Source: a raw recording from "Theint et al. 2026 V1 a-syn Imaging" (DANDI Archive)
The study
Lewy body dementias involve alpha-synuclein aggregates in cortical neurons and impaired visual perception. The authors injected primary visual cortex (V1) of Thy1-jRGECO1a mice with alpha-synuclein pre-formed fibrils, which seed aggregates, or a control solution, then imaged the awake mice through a cranial window over the following months.

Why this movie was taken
It is one of many recordings collected to compare spontaneous and visually evoked activity; it was not chosen for what it shows and may be uneventful. Mouse 899, awake and head-fixed before a black screen, 3 months after injection; the file does not say which injection it got. Two-photon imaging of upper-layer V1. jRGECO1a is a red calcium indicator that brightens in neurons and their processes when they fire; it does not report aggregates. Left: fluorescence. Right: dF/F over each pixel's 30th percentile in this clip, black 0% to white +61%, smoothed; faint flickering grain is photon noise. Pixels 1.1 µm. The clip is 59.6 s, 150 frames, each averaging 4 raw frames taken at 10 Hz (raw 781-1380 of 3000), so brief events are blurred. Frames are rigidly aligned; motion in depth remains and bleaching is uncorrected. The picture may be rotated or mirrored.

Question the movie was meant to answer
What spontaneous calcium activity occurs in this field, where and when?

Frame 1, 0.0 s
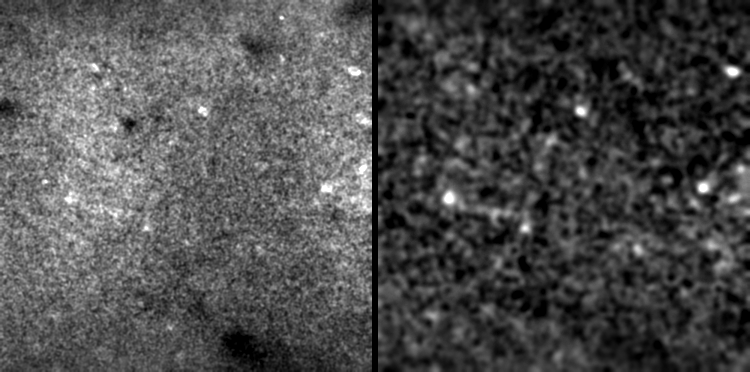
This is a thin optical slice through upper-layer visual cortex of an awake mouse. The Thy1 promoter drives jRGECO1a mainly in excitatory pyramidal neurons. Spikes, and in dendrites synaptic input and local regenerative events, open calcium channels; calcium binds the indicator, which brightens within tens of milliseconds. In Thy1-jRGECO1a lines the signal halves in about 0.11-0.18 s after a visual response (PMC6181368), so a cell can brighten and dim within a frame or two. Most of the slice is a diffuse mesh of dendrites and axons too fine to resolve, but once photon noise is averaged many ring-shaped cell bodies about 10-13 µm across stand out, their nuclei free of indicator. The dark gaps are probably blood vessels, which contain no indicator and shade the tissue below.

With only a black screen ahead, activity should come from recurrent cortical circuits, thalamic input and changes in arousal. The study asks whether seeded alpha-synuclein aggregates alter such activity, but neither aggregates nor this mouse's injection can be read here.

The clip opens mid-activity. The neuropil is already about 10% above its baseline, and five compact elements stand 60% or more above their own quiet contrast. The larger ones, 10-14 µm long, are probably cell bodies; two smaller ones, 7-8 µm, could be somata cut off-centre or thick dendrites. A faint streak runs between those two, about 90 µm apart, and passes another compact element on the way, so it may be a neurite or several aligned structures. One frame cannot show whether these elements fired together or are at the end of earlier transients.

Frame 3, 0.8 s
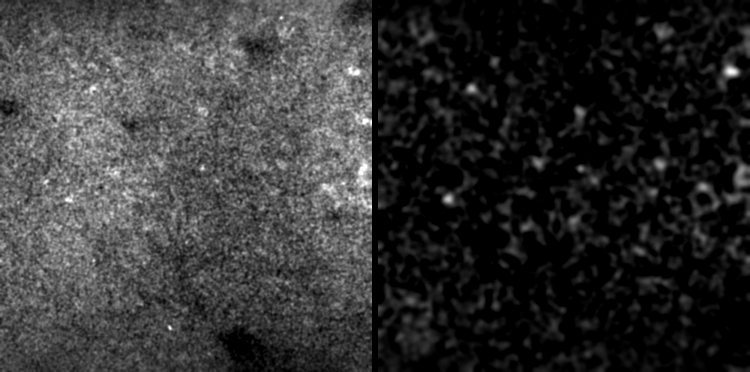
The neuropil loses its opening surge, from about 10% above baseline to just below it by 0.8 s, while several cells stay active. A shared drive to many dendrites and axons probably eases, since the fall is nearly equal in every part of the field and is well within the indicator's decay speed.

The compact elements do not simply follow. Against their surroundings, the cell nearest the field edge stays about 80% above its quiet level and one end of the streak keeps its signal, while the other end falls by almost half within 0.4 s and two other cells dim by 0.8 s. Continued or repeated firing fits the first two, and transients that began before the clip fit the rest. The streak between the two spots is still present at 0.4 s and weak at 0.8 s; because its ends now differ, they may belong to different cells. No strong new transient appears.

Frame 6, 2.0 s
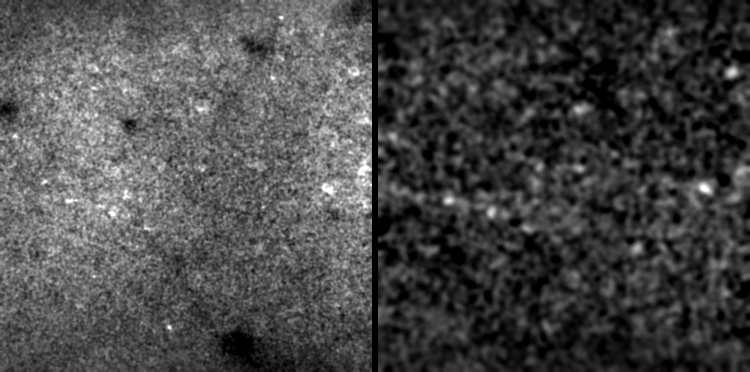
The neuropil dips to about 6% below baseline at 1.2 s and then rises together across the whole field, to about 8% above at 1.6-2.0 s. A broad return of cortical drive or arousal could do this. Small lateral jitter is present, but the vessels keep their outlines and the overall tissue pattern holds, so a large change of depth is an unlikely cause.

One cell just inside the active edge drops almost to its quiet level for the single frame at 1.6 s and is back by 2.0 s. A pause in firing is possible with so fast an indicator, but a slight tissue movement could also hide it, since its neighbour at the edge dims too. On the opposite side, both ends of the faint streak and the compact element between them are raised at 2.0 s. That middle element has been strengthening since 1.2 s, which favours rising calcium in a cell body or thick dendrite over a structure that merely came into focus.

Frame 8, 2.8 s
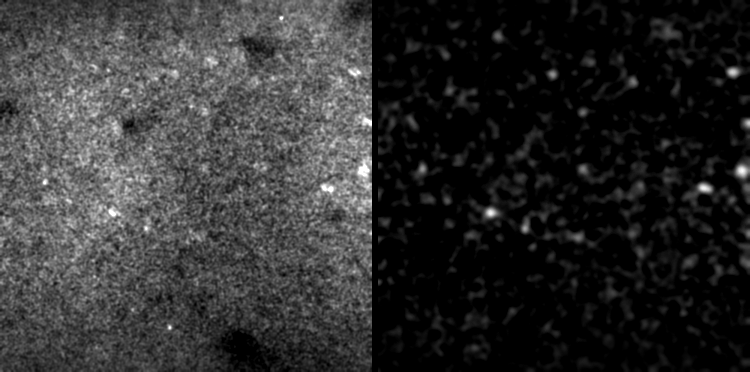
Shared and local signals now separate: several cells keep or raise their calcium while the neuropil around them falls from 9% above baseline at 2.4 s to 3% below at 2.8 s. The fall is field-wide, as expected when a brief shared drive ends, and needs no displacement, because the indicator can lose most of its signal in 0.4 s.

The cell just inside the active edge is as strong at 2.8 s as at 2.4 s, and two neighbours at that edge are also raised, one rising and one easing. Across the field, the middle element on the streak grows further and one end stays strong, while the other end fades. Cells active against a falling background are more likely to be firing themselves than to be carried by the shared signal. Their coincidence may reflect common input, but with 0.4 s frames synchrony is unproven, and the differing ends make a single active neurite less likely.

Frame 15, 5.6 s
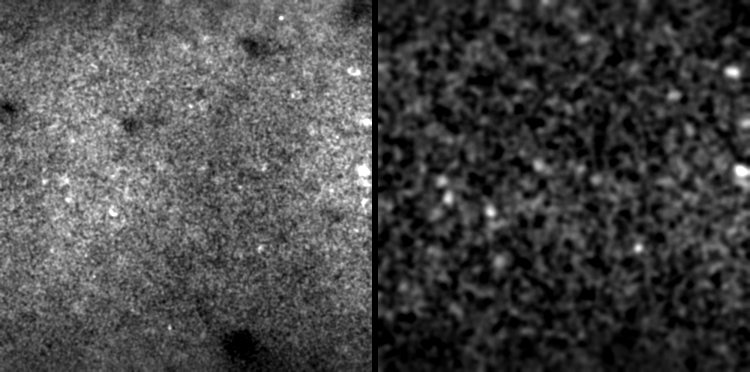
Calcium in individual cells now follows separate courses, which fits sparse, largely independent firing better than one shared event. The cell just inside the active edge is still strong at 3.2 s, falls by more than half at 3.6 s and is quiet by 4.4 s, a plausible end to a bout of firing. Its edge neighbour instead strengthens to a peak at 4.4-4.8 s, and a third edge cell stays steadily raised. Near the middle, another cell rises and falls between 3.2 and 4.0 s.

The middle element of the former streak dips at 3.2 s, recovers at 3.6 s and then stays strongly raised through 5.6 s. The fine tissue pattern also departs briefly at 3.2 s, so that dip may be a moment of slight defocus rather than a pause in firing. The far end of the streak goes quiet.

Neuropil rises modestly by 4.0 s, falls back, then jumps field-wide at 5.6 s to about 8% above baseline as further cells brighten. A network or arousal surge is the simplest reading, since the vessel outlines show no change beyond noise.

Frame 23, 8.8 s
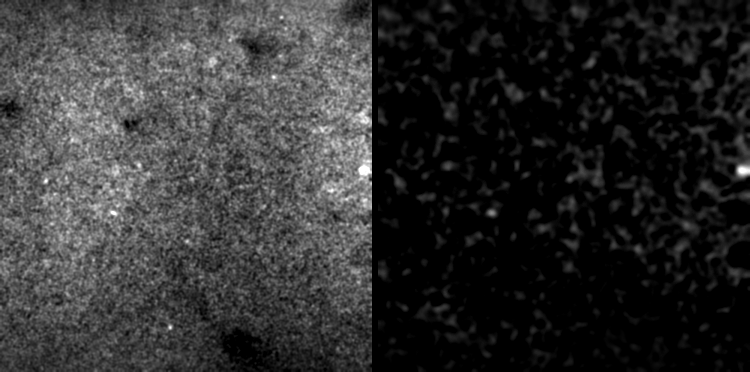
The cortex falls into a quieter state by the end of this interval: the 5.6 s neuropil rise eases, returns at 7.2-7.6 s, then drops to about 3% below baseline by 8.8 s. Declining network drive or arousal could explain this; the vessels show no matching change of focus.

One change is more regional. A patch of neuropil near one corner builds to about 14% above baseline at 7.2 s, when most of the field is at 3-6%, and is back near the level of its surroundings at 7.6 s as the rest catches up. Shared input to neighbouring dendrites and axons is a plausible cause.

Individual cells differ. One edge cell stays raised throughout and is as bright as ever at 8.8 s while the neuropil falls, which favours its own repeated firing. Its neighbour winds down, weak at 7.6 s, partly back at 8.0 s and weak again at 8.4-8.8 s. The former streak's middle element remains one of the strongest signals in the field, while the element at one end brightens at 6.0-6.4 s and has faded by 8.8 s.

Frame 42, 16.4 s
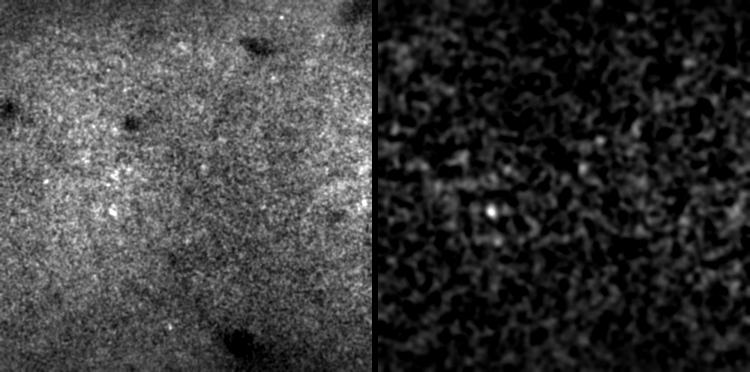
A brief shared episode crosses an otherwise quiet cortex at 12.0-12.8 s. About eight scattered compact elements brighten at 12.4 s, on both sides of the field, and most are back near their quiet level within 0.8 s. Two of them, soma-sized and about 190 µm apart, stay raised together from 12.0-12.4 to 12.8 s. Common input or recurrent excitation could recruit them; 0.4 s frames cannot show who led. The neuropil is only about 6% above baseline at 12.0 s, so the cells carry most of this event.

Around it, sustained activity continues. The former streak's element stays raised in every frame to 16.4 s, and a weaker element in mid-field does the same. The edge cell also holds until about 14.8 s, then drops to roughly half at 15.2-16.4 s, probably the end of a long bout of firing. A further cell on that side brightens sharply at 11.6 s and keeps a lower signal through 13.6 s.

The neuropil dips to about 5% below baseline at 9.6 s, rises at 10.4 and 12.0 s, and otherwise stays within a few percent of baseline.

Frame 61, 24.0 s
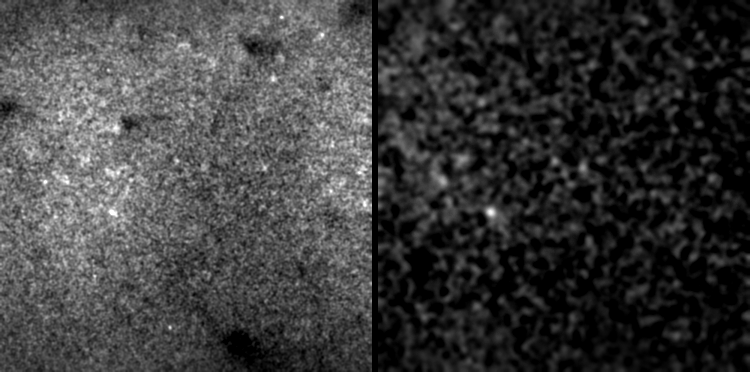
The same two cells, about 190 µm apart, fire together again at 17.2 s, and at least two smaller elements on one of their sides join them. The stronger cell jumps within 0.4 s to about 90% above its quiet contrast and fades over roughly 1.5 s. That is slower than the indicator alone, so spiking probably continued at a falling rate. Their second joint event points to shared input or membership in one local assembly.

The neuropil then sinks from 7% above baseline at 17.2 s to 11% below at 19.6 s, the deepest low so far, and recovers within 0.8 s by 20.4 s. The former streak's element stays bright right through that low, as a cell still in focus and still firing would, so waning network drive explains the low better than displacement. This cell's raised calcium now spans the whole interval, which needs repeated firing or sustained calcium entry.

As the neuropil returns, other cells take over: one near mid-field at 20.4-20.8 s and one on the side opposite the earlier edge activity at 20.8-21.6 s. The mid-field element persists. The neuropil dips slightly at 22.4-22.8 s and rises again by 24.0 s, more on one side.

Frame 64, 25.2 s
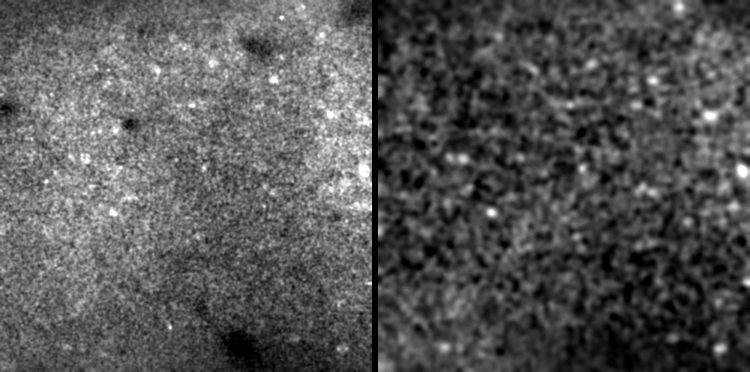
The cortex enters its broadest episode of raised calcium so far. Neuropil is about 4% above baseline at 24.4 s, 8% at 24.8 s and 14% at 25.2 s, with the whole field rising and the side opposite the former streak reaching nearly 20%. Many dendrites and axons probably received shared recurrent or arousal-related drive. In other work, spontaneous and stimulus-independent neuropil signals are coherent over at least 200 µm (PMC5519560), so a field-wide rise of this kind is expected of shared input.

About nine compact elements stand out at 25.2 s, several along that same side, so some cells also fired strongly as the drive grew. One of the two cells that fired together at 17.2 s is among them; its partner has only begun to rise. A spreading wave cannot be established from two frames.

The small vessel keeps its contrast and the fine tissue pattern is unchanged, so displacement is a weak rival. The former streak's element stays raised throughout, changing little as the shared signal builds.

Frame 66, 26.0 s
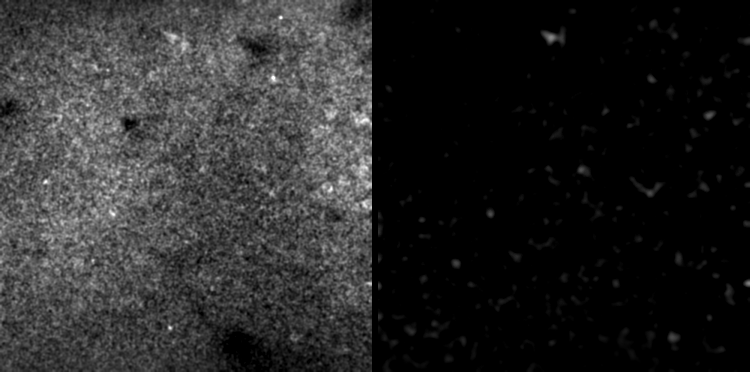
The broad calcium episode ends within 0.8 s, while individual cells outlast it. The neuropil falls from 14% above baseline at 25.2 s to 7% at 25.6 s and about 10% below at 26.0 s, similar in every part of the field.

The two cells that fired together at 12.4 and 17.2 s are both strong at 25.6 s, one near the active edge and the other far away along an adjacent side. This third joint event supports shared input to the pair. At 26.0 s both have dimmed but still stand 40-50% above their quiet contrast, and the former streak's element and the mid-field element also stay raised. Cells that remain visible in place while the neuropil collapses argue against the tissue having left focus; the fine tissue pattern does not change either.

The drop is not too fast for calcium, since the indicator halves in well under 0.4 s. Nor does falling below baseline mean silence: the neuropil is above this reference about 70% of the time, so the low marks an unusually quiet moment. Withdrawal of shared drive, perhaps as arousal changes, is the likeliest cause, though behaviour is not shown.

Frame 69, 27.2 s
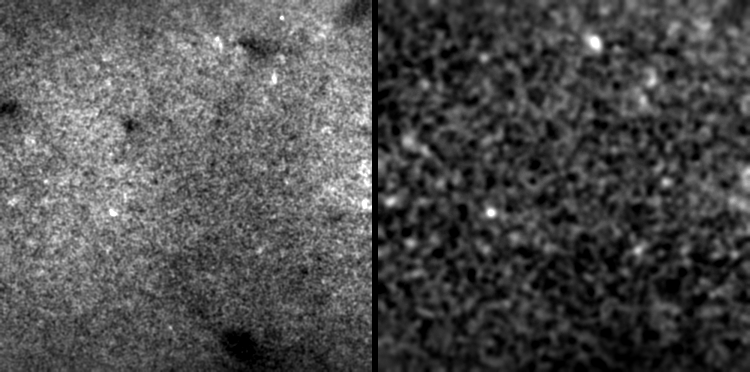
The cortex rebounds from the low and, by 27.2 s, enters another broad rise in calcium with strong local activity. Neuropil recovers to about 5% above baseline at 26.4 s, returns to baseline at 26.8 s, then reaches 11% at 27.2 s, least near the large vessel. The two co-active cells are back near their quiet level by 26.4 s, so their bout lasted about a second.

The later rise could reflect renewed recurrent or arousal-related drive. A soma-sized element beside a vessel climbs from quiet at 26.4 s through 26.8 s to the strongest signal at 27.2 s, and another at the opposite field edge joins it at 27.2 s. This two-step climb in one place fits a cell beginning to fire better than a structure entering focus. The former streak's element stays raised throughout, slightly more so at 27.2 s, and so keeps up its own sustained activity rather than starting a new event. The new cells rise with the neuropil, which is compatible with common input, but synchrony finer than 0.4 s is open.

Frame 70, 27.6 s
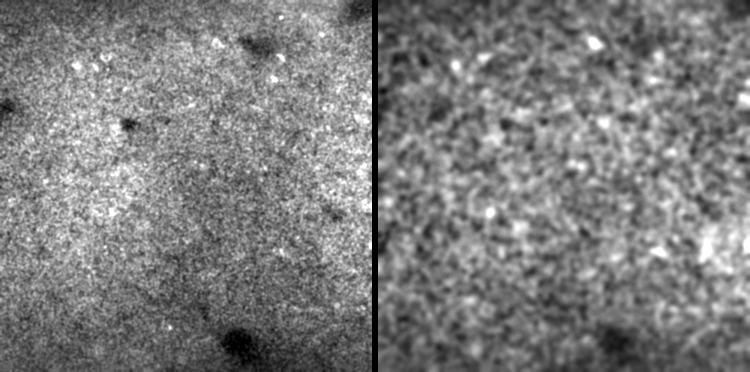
The cortex reaches a much stronger peak of calcium: within 0.4 s the neuropil rises from 11% to 30% above baseline, in every part of the field, so 27.2 s was only its modest beginning. The peak is highest, near 38%, along the edge opposite the former streak, where a patch of neuropil brightens around an elongated element. Shared recurrent or arousal-related input, strongest locally, would explain this. Small static bright puncta do not brighten with it, which excludes a change in illumination or detection.

The tissue may also have shifted slightly. The fine pattern of the field begins to differ from what it was, while the vessels stay put, as a small change of depth would produce. A movement of the mouse could accompany such a surge, but so small a shift would not raise the whole neuropil by a third.

The cell beside a vessel stays strong. The former streak's element stands out less against its surroundings, mainly because the neuropil around it has risen; several small elements on the small vessel's side appear together and could be newly active or newly in focus.

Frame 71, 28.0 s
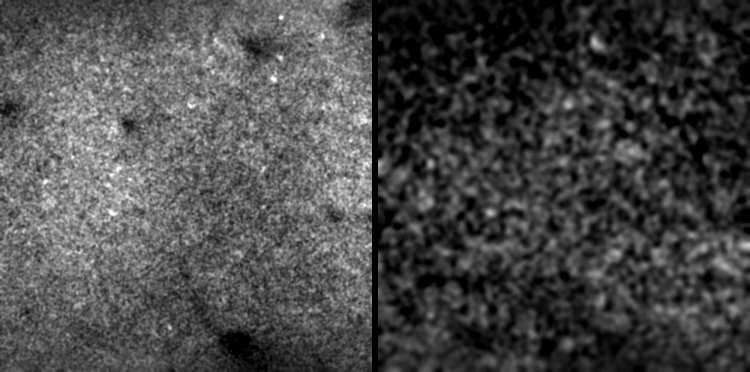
The broad calcium rise collapses within 0.4 s, from 30% to about 9% above baseline. The fall is uneven: the side with the cell beside a vessel is down to 2-6%, while the neuropil toward the large vessel and the active edge still holds 9-17%. A shared surge of drive ending, with calcium clearing or input lasting longest where the rise was largest, would leave this pattern. Losing two thirds of the rise in 0.4 s is within the indicator's reach.

The fine pattern of the tissue has changed a little further, while the vessels and static puncta remain in place. A small displacement in depth therefore probably occurred during the surge, perhaps with a movement of the mouse, and could make some cells fade or appear without explaining the field-wide change.

The cell beside the vessel keeps its place and dims, as decay after its bout would. The former streak's element is still raised, below its earlier strength. A small element on the side away from the active edge begins to brighten.

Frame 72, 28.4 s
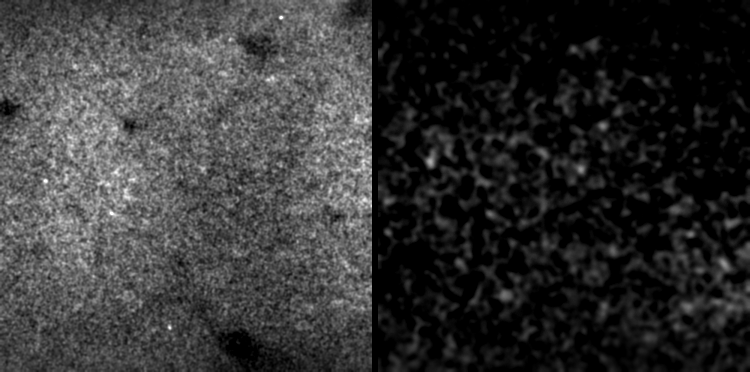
The surge is over: the neuropil settles close to its ordinary baseline, about 1% below on average, with no deep low like that at 26.0 s. A gradient remains. The side with the cell beside a vessel is 3-4% below baseline, while the corner by the large vessel and the active edge is still up to 5% above, the last remnant of the regional peak. Slower clearance or longer input where calcium rose most would explain it.

The cell beside the vessel fades in place, nearly 2 s after it began to rise, as expected at the end of a bout. The former streak's element is weaker than before but still above its surroundings; after the slight change of focus at 27.6-28.0 s, less firing and partial loss of focus both remain possible.

Elsewhere a small element strengthens for a second frame, and another begins to rise on the same side. New local firing is therefore under way while the shared signal is low. The wider mid-field patch is gone, so it gives no evidence of sustained somatic firing.

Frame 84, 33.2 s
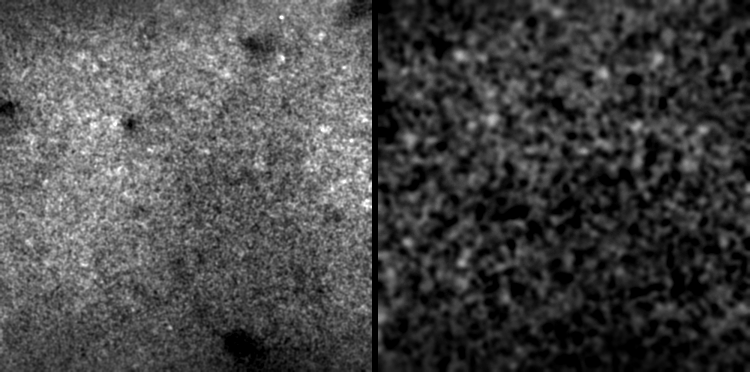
One cell produces the clearest local transient of this interval. It is quiet at 28.4 s, rising at 28.8 s, very strong at 29.2 s, dimming at 29.6 s and almost gone by 30.0 s, in one place while the neuropil stays within a few percent of baseline. A stepwise rise and fall over about a second, in a soma-sized element, fits a burst of spikes better than a structure crossing the focal plane. Two smaller elements deeper in the same half of the field peak at 28.8-29.2 s and fade more slowly, so several neighbours may have shared an input after the surge.

The former streak's element, active since the start of the clip, declines over 29-31 s and is quiet from 31.6 s. The mid-field element declines over a similar period. Because the tissue focus shifted slightly at 27.6-28.0 s, an end to firing and a partial loss of focus are both possible, though a gradual decline fits the former better.

The neuropil rises modestly at 30.0 s, mainly on the large vessel's side, dips to 2% below baseline at 30.8-31.6 s, then climbs to 8% at 33.2 s, now mostly on the opposite side. Different inputs may dominate in turn.

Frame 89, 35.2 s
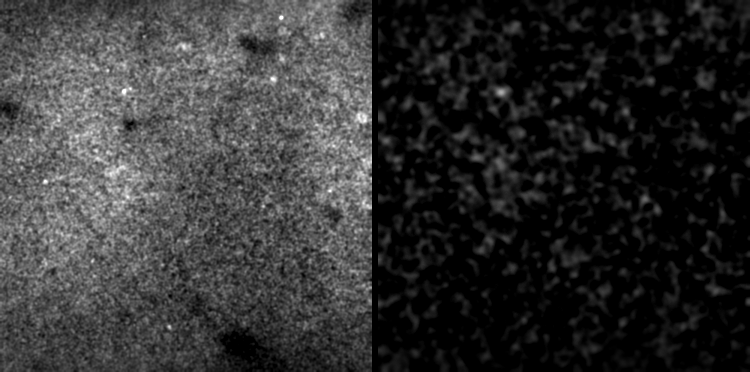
One cell gives a clean transient, probably a burst of spikes in its soma. It sits far from the large vessel, is already raised at 33.2 s, peaks at 33.6 s, then dims through 34.0-34.8 s and is near background by 35.2 s. It keeps its place while the neuropil falls, partly recovers and falls again, so neither the shared signal nor simple movement explains it well. A decay this long outlasts the indicator and suggests that firing tapered off.

Three other elements are also bright at 33.6 s, including the cell beside a vessel that was active in the 27.6 s surge. It and one in mid-field are about a third to a half weaker by 34.0 s, normal for calcium clearance at this speed. Activity then passes to others: an element at the edge away from the large vessel is strong at 34.0 s and fades over the next second, and a mid-field one is raised at 34.4-34.8 s.

The neuropil drifts down from 8% above baseline at 33.2 s to about 2% below at 35.2 s, lowest on the large vessel's side. This modest fall fits waning drive, with no sign of a change in focus.

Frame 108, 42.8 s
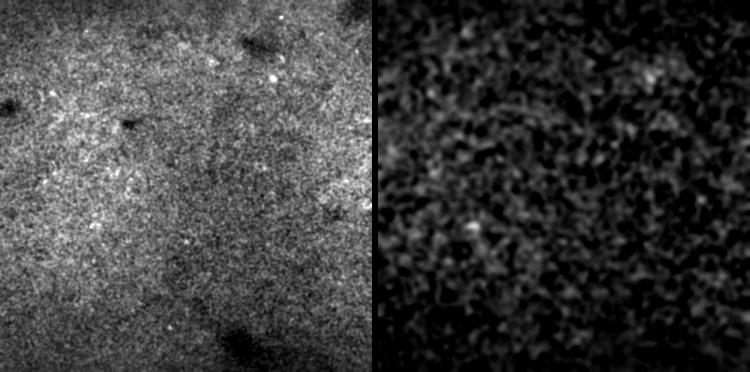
The two co-active cells fire together a fourth time, giving the strongest local signals of this interval. Both begin to rise at 39.6 s, are very bright at 40.0-40.4 s and lie about 190 µm apart, one at the field edge opposite the large vessel and the other along an adjacent side. The first stays up through 40.8 s and is gone by 41.6 s. The second dips at 40.8 s and is raised again at 41.2-41.6 s, which suggests a further burst. It also fires alone at 36.8-37.2 s, so the pair often, but not always, acts together. Across the clip so far their signals rise and fall together far more than shuffled timing would give, as expected of neurons sharing input or linked in a local assembly; direct connection is only a guess.

The neuropil reaches its low, about 6% below baseline, at 35.6 s, then rises briefly at 36.8 and 37.6 s, the latter strongest away from the large vessel. A rise of about 8% at 40.0 s comes with the pair's event, so shared drive may have helped recruit them. By 42.4-42.8 s a separate compact element brightens at the opposite side.

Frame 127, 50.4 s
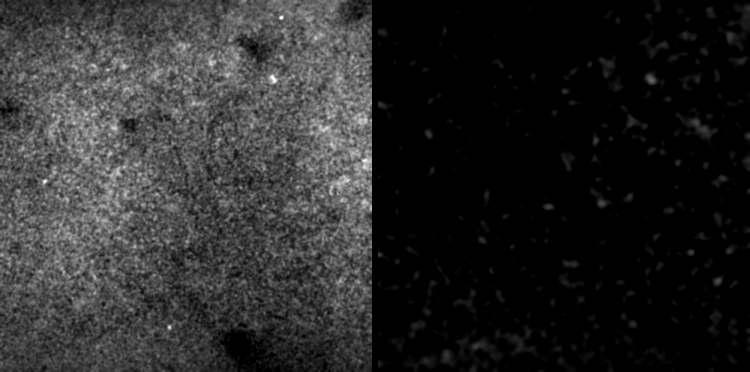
The cortex passes from patchy, moderate activity into a slow decline that ends in a field-wide low. The cell that brightened at 42.4 s is quiet at 43.6-44.0 s, returns at 44.8 s, peaks at 45.6 s and fades at 46.0 s. It stays quiet while neuropil and other elements on its side are raised at 44.0 s, so two bursts in one soma fit better than a shared signal. An element at that edge is strong only at 44.0-44.4 s.

The neuropil drops briefly to about 8% below baseline at 46.0 s and recovers within 0.4 s. Two ring-like profiles then brighten, one on the opposite side at 46.4 s and one near a small vessel at 48.0 s. Both mark cell bodies, whose nuclei exclude the indicator, and rings at these places are faintly visible at rest, so they probably became more active rather than newly entering focus. Neuropil in the corner near the second is raised at 47.6-48.0 s, suggesting local shared input, while the far side is near baseline.

From 48.4 s the neuropil slides down in steps to about 9% below baseline at 50.4 s. So gradual a fall fits waning drive; static puncta hold, and bleaching is too slight to matter.

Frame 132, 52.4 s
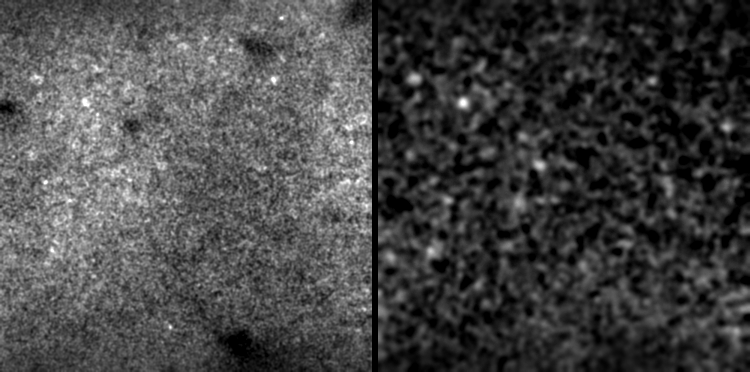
The cortex climbs out of the 50.4 s low into modest, patchy activity, with cells switching on in turn. Neuropil is back at baseline by 50.8 s, 5% above at 51.2 s, lower at 51.6 s and 7-8% above at 52.4 s. Renewed drive is the simplest cause, since the vessels and fine tissue pattern hold.

The first local response comes in the corner beyond the large vessel, where one element jumps at 50.8 s, as the neuropil returns, and stays raised while slowly weakening through 52.4 s. On the same side, another near the edge is absent at 51.6 s, bright at 52.0 s and weaker but in place at 52.4 s, as calcium clearing after a brief burst would be. A mid-field element starts at 51.6 s and holds its level at 52.0-52.4 s.

On the opposite side, a strong element appears at 52.4 s beside a soma-sized neighbour already raised at 52.0 s. Their staggered onsets favour separate firing within a common upswing over a single refocusing event.

The punctum beside a vessel stays mildly raised throughout, so its steady signal suggests no discrete burst.

